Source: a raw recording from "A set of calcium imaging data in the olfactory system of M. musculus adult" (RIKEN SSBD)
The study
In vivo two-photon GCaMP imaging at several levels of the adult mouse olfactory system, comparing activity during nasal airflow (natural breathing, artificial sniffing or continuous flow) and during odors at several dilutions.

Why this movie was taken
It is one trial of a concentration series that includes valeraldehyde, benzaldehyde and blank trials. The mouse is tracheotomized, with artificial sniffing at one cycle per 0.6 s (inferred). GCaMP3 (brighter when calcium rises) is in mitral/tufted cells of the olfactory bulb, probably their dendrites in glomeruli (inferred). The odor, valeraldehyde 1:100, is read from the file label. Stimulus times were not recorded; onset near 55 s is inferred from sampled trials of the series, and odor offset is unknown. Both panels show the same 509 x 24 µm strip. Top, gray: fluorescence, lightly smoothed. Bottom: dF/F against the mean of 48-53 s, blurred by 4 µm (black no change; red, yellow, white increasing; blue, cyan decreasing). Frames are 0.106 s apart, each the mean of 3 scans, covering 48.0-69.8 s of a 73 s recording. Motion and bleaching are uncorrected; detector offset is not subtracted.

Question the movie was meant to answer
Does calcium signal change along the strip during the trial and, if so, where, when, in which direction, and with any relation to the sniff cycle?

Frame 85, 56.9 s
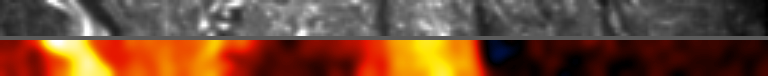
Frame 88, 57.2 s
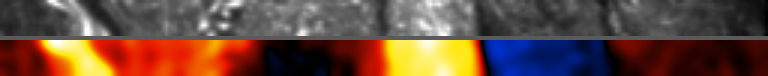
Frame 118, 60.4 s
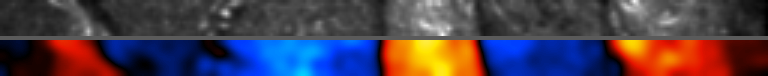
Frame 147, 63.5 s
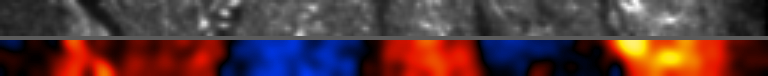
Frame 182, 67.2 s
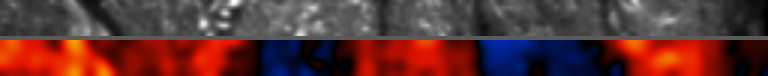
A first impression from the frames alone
At the probable odor-off switch one territory collapses while another climbs to its maximum. Frames: near 61.4 s the between-band cells lose more than half their signal, while the far end skips a trough and reaches its largest signal of the trial near 62.2 s (bright plateau in the kymograph), then declines for seconds with the rhythm on it. Earlier notes record a common shift at 61.3-61.5 s in blank and benzaldehyde trials, so the time probably marks an air-stream change. Inference: the far-end maximum could be an odor-off response, release from inhibition driven by the between-band glomerulus or others, or a direct pressure response to the valve. The opposite signs argue against a global brightness or focus change.

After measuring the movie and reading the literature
Odor switch flips one territory's sniff timing
In one recording, when a strong odor was probably switched off, one odor-activated patch of the mouse olfactory bulb lost almost half its signal, while another rose briefly as its rhythm jumped by half a sniff cycle, so that one dip was filled in and its later peaks fell at the opposite moment of each artificial sniff.

The territories are probably glomeruli with mitral and tufted cell dendrites, each paced by the artificial sniff at its own point in a 0.6 s cycle. What caused the event is untested: there is no valve or concentration record and only one valeraldehyde trial.

The first reader's event is real. At 61.4 s the between-band territory falls from a mean of +132% to +70%. The far end rises from +80% to +102% for about two cycles, peaking at +121%. That only just beats its onset peak of +116%, so the maximum is true but narrow. Lateral drift and saturation are negligible, and dark bands barely change.

The 'skipped trough' is a timing jump. The far-end rhythm shifts by half a cycle, 188 deg (SD 6), while between-band shifts by 11 deg. The result holds for 45 analysis choices (170-205 deg) and across the territory's pixels. Of 185 overlapping measurements at other times none exceeds 46 deg. Averaging three scans per frame cannot produce this in one territory only.

Counts limit the claim. A half-cycle flip occurs in 1 of 23 territory-trials. Jumps of at least 90 deg occur in 5 of 8 at 1:100 and in 0 of 15 in the blank and lower doses. These are few trials from one mouse, and one of the five is a suppressed, weak territory.

The blank shows that the air stream changes then: its central territory steps from -14% to +37%. Its far end falls and keeps its timing, so neither a valve without odor nor a pump slip explains the flip.

Release from between-band inhibition is a poor account. The far end recovered from 58 s with between-band still high, and after the switch both decline together (r = 0.82); in benzaldehyde 1:100 they rise and fall together (r = 0.98). They do anticorrelate before the switch (r = -0.79), and unseen neighbours remain possible.

I favour washout of strong odor, moving some inputs out of a saturated or suppressed range. Slow decays, the left end's late response and the inverted dose order of one territory fit. Against it, a delay growing with dose appears only in the left end; territory A and the central one run the other way.

OFF responses are established; the nearest paper opened is PMC13066794. Odor phase shifts are reported as the subject of the probable source, which I could not open. What may be new is a half-cycle flip of an excited territory at strong-odor offset: a lead from one trial.

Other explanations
1. Release from inhibition by the between-band territory: about 10%. For: opposite steps at the switch, and slow traces anticorrelate at 57.5-61.2 s (r = -0.79), on a between-band decline of only 10-15 points. Against: the far end recovers from about 58 s while between-band is above +130%; afterwards both decline together (r = +0.82); in Bz 1:100 both rise then fall together (r = +0.98). Blank has no between-band drop, so it is no clean test. Release from other or unseen territories: about 20%, untested.

2. Direct pressure or valve response: about 5%. Against: blank far end falls with no phase change. It cannot be excluded that the odor line and blank line switch with different pressure.

3. Brightness, focus or motion artefact: under 3%. Opposite signs, stable landmarks, dark bands changed by 4% or less except the one bordering between-band (-19.5%), and next-door phase nearly unchanged. Axial motion was not measured directly.

4. Brief bolus at valve closing: about 15%. For: Bz 1:100 between-band peaks at 61.6-61.8 s. Against: between-band falls at once in this movie, and the new phase lasts over 7 s.

5. Return to the pre-odor airflow phase: about 10%. Against: far-end airflow phase in blank, Bz 1:900 and Bz 1:8100 is about 0-25 deg, near its odor phase (-12) and opposite to 173. Its baseline here is unmodulated, so not fully closed.

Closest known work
Nearest: PMC13066794 (opened, passages): inverted, long-lasting OFF responses after odor offset in mouse olfactory bulb, including rebound after suppression. Same: offset recruits a response lasting seconds. Differs: nearly separate ON and OFF ensembles at fixed concentrations; passages read had no sniff-phase analysis. Left as new: a territory already excited by odor gains signal and flips phase at the switch, in one trial.

PMC3578271 (opened, passages): OFF responses in juxtaglomerular cells (3%) and glomeruli (2%). Same: offset-locked calcium rise. Differs: no sniff-phase result in passages read.

PMC6397952 (opened, passages): some mitral/tufted cells signal concentration decrements. Differs: spike counts per sniff, small steps.

PMC4672005 (opened, passages): latency across concentration and adaptation; a base for dose-dependent timing. Differs: onset sniffs.

PMC7378796 (opened, passages) and PMC12506969 (opened, passages): sniff locking, odor phase advance, summary of Iwata. Differs: not offset, in passages read.

PMC8059884 (opened, passages): glutamate input can outlast odor. Differs: no phase flip in passages read.

PMC6597857 (opened, passages) and PMC3027679 (opened, passages): inhalation-linked timing and flow rate; nothing matching at offset in passages read.

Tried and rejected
Rejected: lateral drift, brightness and saturation; valve pressure without odor and pump slip; between-band release as main cause; two mixed pixel populations; dependence on ROI, assumed period or trend; ordinary phase wander (0 of 185 pseudo-switch measurements). Withdrawn: a general dose-ordered phase delay, since only the left end shows it and A and central run in reverse.

Effect of processing: each frame averages 3 scans (0.106 s), about 5.6 frames per sniff, and the dF/F panel is spatially blurred. This smooths peaks and limits timing to about 0.1 s, but the same averaging applies before and after the switch and to the between-band territory, so it cannot make a 0.3-s flip in one territory. The strip is a single narrow excerpt: neighbours outside it are unseen, and whether its territories are single glomeruli is inferred. Fixed baseline with no bleaching correction affects levels, not phase. Colour inversion was approximate (fit error up to 20-22 RGB levels), so gray values are primary. A last literature search was refused for lack of budget.

